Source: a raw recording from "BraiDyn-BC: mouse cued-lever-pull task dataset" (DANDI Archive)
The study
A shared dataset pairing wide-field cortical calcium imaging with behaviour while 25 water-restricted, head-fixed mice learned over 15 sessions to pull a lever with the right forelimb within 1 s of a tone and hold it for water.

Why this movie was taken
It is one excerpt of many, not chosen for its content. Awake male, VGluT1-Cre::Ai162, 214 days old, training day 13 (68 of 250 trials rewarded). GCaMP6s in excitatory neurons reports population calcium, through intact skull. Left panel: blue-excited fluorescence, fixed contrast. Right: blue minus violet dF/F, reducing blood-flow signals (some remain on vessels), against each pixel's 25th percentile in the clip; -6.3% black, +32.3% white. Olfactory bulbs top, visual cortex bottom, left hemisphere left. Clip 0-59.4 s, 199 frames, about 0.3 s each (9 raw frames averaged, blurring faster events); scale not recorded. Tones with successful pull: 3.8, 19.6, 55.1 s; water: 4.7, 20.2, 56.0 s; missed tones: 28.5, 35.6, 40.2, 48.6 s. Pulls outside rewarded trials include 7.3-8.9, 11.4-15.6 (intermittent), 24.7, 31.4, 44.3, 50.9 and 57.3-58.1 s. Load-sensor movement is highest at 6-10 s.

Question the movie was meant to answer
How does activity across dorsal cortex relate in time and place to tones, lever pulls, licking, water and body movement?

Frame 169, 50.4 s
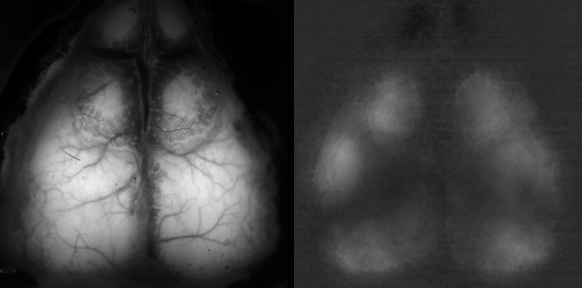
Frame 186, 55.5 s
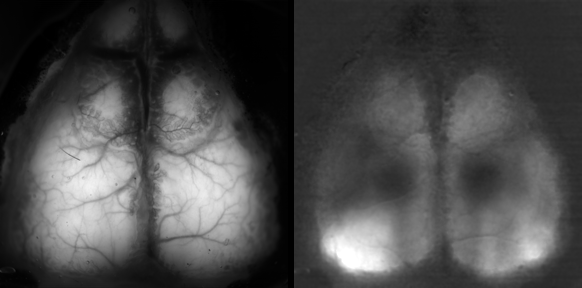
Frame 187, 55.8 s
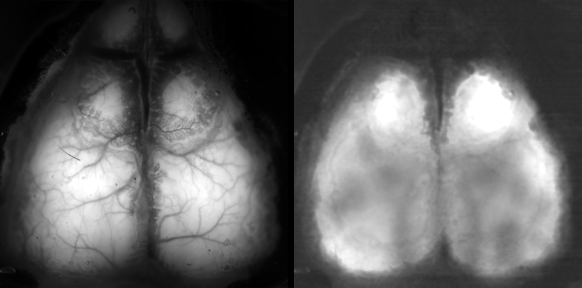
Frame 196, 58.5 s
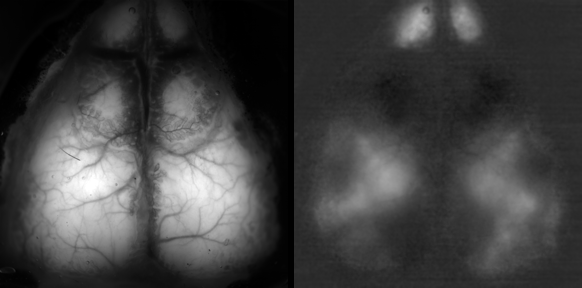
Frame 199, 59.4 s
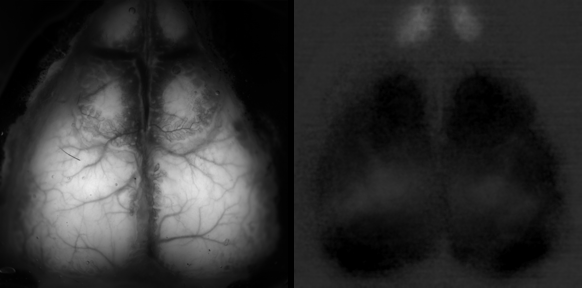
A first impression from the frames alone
The same central patch switches from a local minimum to the brightest part of cortex within about 3 s. Seen: at 54.3 and 55.5 s a compact, round, paired hole sits in central cortex while medial frontal, midline and visual cortex are active. By 57.6 s the most active spot lies at closely the same position on both sides. The 21.9 s hot spot and the relative holes during the frontal bursts at 3.3, 4.5 and 35.4 s also fall there. Inference: one body-map compartment may be held low, by lost input or active inhibition, while the body is still and frontal cortex is active, then driven by touch and proprioception once the body moves. The notes describe troughs and peaks but not that they share one compact site. Alternatives are simple absence of tonic body input, the 25th-percentile reference, or residual blood signal.

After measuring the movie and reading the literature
Body-touch patch lags, then lights with movement
In this one-minute clip a paired spot in the probable body-sensing part of mouse cortex is darker than its surroundings while other areas light up, and about two to three seconds later becomes the brightest spot as the body moves; in all six clips the spot gains on its surroundings with movement, but in other clips the dark and bright spots often do not sit in exactly the same place.

The named episode is real. At 54.3-55.8 s a paired spot in central cortex is darker than its surroundings while frontal, midline and visual cortex are active; by 57.3-57.9 s it is the brightest spot, 3-14 px from the earlier hole. The left site goes from -3.3% against 2.6% in its ring to 24.2% against 11.3%. Raw blue fluorescence shows both phases, and five baselines keep them. A true violet trace could not be examined; the implied one adds about 1.3% to the left hole. Raw-blue values in the bright phase are saturated.

The wider claim, that one compartment repeatedly switches, is weaker. Across six clips 37 of 110 compact minima lie within 15 px of the local hot spot, about twice chance. Overlap is good on the left in 16130728, 16130726 and 16130928, but absent on the right in the latter two, and in 16130928 right seven minima sit 25-31 px from the hot spot. Hot spots follow minima no more often than expected (83 of 110, about 80 expected). The first reader's refutation criterion, centres lying apart, is therefore partly met.

What does hold in 6 of 6 clips, from four mice, is the relation to movement: the site gains on its ring as the load sensor rises (per side 0.61-0.83), lying above the ring in moving bins and slightly below in still ones. One clip barely beats its shift control. The ring also follows movement, so the difference is one of gain within a broad somatosensory response.

Is the spot held down? Mostly not, on this evidence. Its frame-to-frame changes correlate positively with frontal changes in 6 of 6 clips during stillness, though less than the ring's. Against this, it falls during 18 of 53 still frontal rises while the ring falls in 8, and drops briefly at 54.0-54.6 s. So simple weak participation is favoured, and inhibition is not excluded. Hindlimb/trunk identity and a touch or posture drive are inferred from position and behaviour; neither was tested, and motor copy or arousal could serve.

The source paper reports movement-related somatosensory activity, and a caption suggests maps around the pull, but passages read do not describe this spot. The nearest opened paper, PMC10986998, already shows limb somatosensory cortex best separating rest from locomotion; PMC9671502 reports a negative phase before lever pulls. What remains new is a descriptive relative hole in a chosen one-minute excerpt. Interest is low.

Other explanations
(1) Two neighbouring compartments or a movable minimum rather than one shared site: about 0.4 across the dataset (may coexist with the best reading), lower for the named episode. For: consistent 25-31 px separation on the right in 16130928, 15-20 px in 16130728; only 37 of 110 minima in six clips within 15 px (19 expected); averaged-map overlap only in main (8 and 14 px) and 16130928 left (12 px), with other offsets 18-50 px. Against: enrichment about twofold, and left offsets of 0-8 px repeat in 16130728.
(2) Active inhibition: about 0.08. For: left site falls -0.7 to -3.3% while frontal rises 3.1 to 9.7% over 54.0-54.6 s; in still frontal rises >2% the site falls in 18 of 53 vs the ring in 8 of 53 (computed from a check fractions; 16130975 has no such rise). Still-frame contrast vs frontal level is negative in 5 of 6 (-0.11 to -0.62). Against: mean site change in those rises is positive in all five clips with any; site level vs frontal is not significantly negative in any clip (rho -0.05 to 0.43, two slightly negative). Autocorrelated frames make p values weak.
(3) Residual blood signal as main cause: about 0.05. Raw blue shows both phases, but true violet is unavailable.
(4) Percentile baseline: below 0.03.

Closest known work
PMC10986998 (opened), nearest: wide-field calcium imaging in which somatosensory forelimb and hindlimb areas best separate rest from locomotion. Same: limb S1 as the strongest movement/rest signal. Differs: treadmill decoding; no relative hole described in passages read. Left as new: only the description of a compact relative hole at or near this site before the bright phase.
PMC9671502 (opened): self-initiated lever pulls preceded by a stereotyped signal in motor and limb cortex, with a negative phase from about 5 s and fewer body movements. Differs: uncued, averaged ROI traces, motor inhibition stressed; here frontal cortex is up during the hole.
PMC10120783 (opened): widespread activation at locomotion start, then S1 largest in steady walk. Differs: no compact minimum in passages read.
PMC8285666 (opened): transient orofacial sensorimotor suppression beside secondary motor activation, with spiking. Different body part and task.
PMC5883328 (opened): limb sensorimotor cortex depolarises and barrel cortex hyperpolarises with running.
PMC10097678 (abstract only): forelimb proprioceptive cortex mapped.

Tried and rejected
Event-based co-location: 37 of 110 compact minima within 15 px of the hot spot vs about 19 expected; strongly side- and movie-dependent. Some minima are noise or window-edge positions, so this is conservative.
Obligatory sequence: hot spot within 4 s in 83 of 110 minima vs about 80 expected from each clip's base rate: no excess, so the timing of the named switch is not shown to be special.
Averaged still-plus-frontal maps: co-location in main and one side of 16130928 only.
Global-minimum count: at site in 15, 25, 4, 18, 14, 8 of 199 frames (main, 728, 726, 928, 888, 975) vs about 9 expected by area.
Implied violet in hot frames: rejected for saturation.
Projection, averaging, excerpting: 0.3 s averaging blurs timing but cannot plausibly make a bilateral site flip sign; the per-pixel 25th percentile was tested; each clip is only 1 min of a 30 min session and this episode was selected because it was striking, so its strength overstates the typical case.

